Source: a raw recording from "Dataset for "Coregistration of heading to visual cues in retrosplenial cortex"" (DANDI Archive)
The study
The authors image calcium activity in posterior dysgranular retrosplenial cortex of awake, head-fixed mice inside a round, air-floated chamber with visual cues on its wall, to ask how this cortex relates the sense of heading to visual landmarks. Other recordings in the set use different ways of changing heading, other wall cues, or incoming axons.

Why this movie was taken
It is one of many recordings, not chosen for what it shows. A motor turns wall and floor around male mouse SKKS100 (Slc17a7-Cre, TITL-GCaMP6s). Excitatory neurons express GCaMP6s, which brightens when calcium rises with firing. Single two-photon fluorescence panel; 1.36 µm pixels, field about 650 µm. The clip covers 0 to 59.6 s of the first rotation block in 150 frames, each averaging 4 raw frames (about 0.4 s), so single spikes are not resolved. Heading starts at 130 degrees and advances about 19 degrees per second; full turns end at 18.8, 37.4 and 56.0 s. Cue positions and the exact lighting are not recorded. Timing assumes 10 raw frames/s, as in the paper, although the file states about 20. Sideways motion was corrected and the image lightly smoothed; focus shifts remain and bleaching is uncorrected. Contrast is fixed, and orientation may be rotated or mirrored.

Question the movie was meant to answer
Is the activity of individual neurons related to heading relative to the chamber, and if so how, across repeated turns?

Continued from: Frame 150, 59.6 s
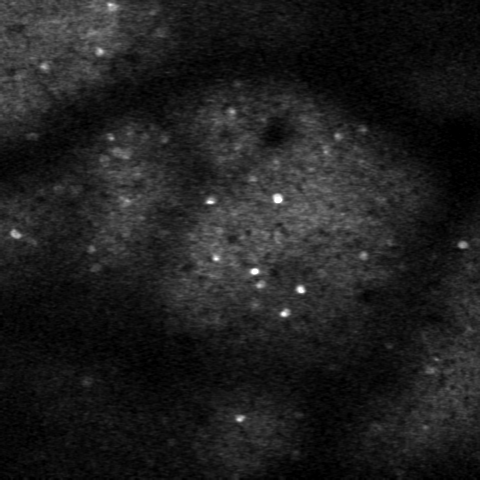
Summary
Spikes in excitatory retrosplenial neurons let calcium in. GCaMP6s reports this within a few hundred milliseconds and fades over a second or more; in population imaging of this kind most isolated single spikes go undetected (PMC8060029). With the head still and the chamber turning, any heading signal would have to come from sight, floor motion, stepping or elapsed time. From 0 to 59.6 s a sparse, changing set of neurons was active. Some probably fired short bursts (3.6, 6.8, 30.4 s). Others stayed bright for seconds, probably through repeated spikes, such as an upper neuron of the lower central column (33.6 to 41.6 s). An upper-corner neuron was strong near 11.2 s, and column neurons took over at different times from 44.0 to 58.8 s. Many cells also brightened together near 4.8, 14.4, 22.4, 30.4 and 57.6 s, and the haze of dendrites and axons rose by up to about 20%, which fits shared drive better than movement in depth. The brightest central neuron stayed near the display limit nearly throughout, reflecting sustained firing or high resting signal.

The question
Partly. Most activity was not locked to heading. Of the 100 brightest cell-sized spots, 8 repeated across turns better than 95% of random realignments, against 5 expected by chance, and the population pattern was no more alike at matched headings than at shifted ones. The best single candidate is a left-cluster neuron: it was strong near 130 degrees at 0 to 2, 18.0 to 18.8 and 37.6 s and gained more weakly at 55.6 s, with smaller activity elsewhere (30.8 s, near 5 degrees). Its evidence is borderline even alone, and it was picked from many. An upper-corner cell was strong near 60 to 160 degrees on the last two turns but silent at 18.8 s. The lower-left burst cell fired near 190 to 220 degrees on the first two turns but not the third. The low-left neuron faded once, after 17.2 s, and is no candidate; the right cell of the lower central pair was bright at most angles on the second turn. Three turns leave weak or broad tuning open.

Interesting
1. Close neighbours often changed in opposite directions (16.0, 30.4 to 31.2, 33.6 s). This could mean separate inputs or local inhibition. I am fairly confident of the divergence, not the cause. Overlap-corrected traces, then silencing of interneurons, would test it.

2. Shared surges recurred with brighter haze and fine processes. Where interference did not hide it, the pattern of dark nuclei changed no more than between ordinary frames, so a large depth shift is unlikely and calcium entry into many cells and processes is favoured. My confidence is moderate, because small shifts would escape this check. They were not reliably tied to turn phase. Recording pupil, stepping and a calcium-independent fluorophore together would identify the drive.

3. Some neurons changed state over tens of seconds: the low-left cell was bright at 0.0 and 11.2 s but dim by 29.2 s, while a far-left cell and a right-side cell appeared only after about 45 and 25 s. Another right-side cell was bright until about 41.6 s, weak from 46 to 53 s, then partly recovered near 55.6 s. Neurons may enter and leave the active set independently of heading. My confidence is moderate to low, because the background pattern also drifted slowly over the minute, as slow depth drift would cause. Longer volumetric imaging, with stationary periods and both rotation directions, would test it.

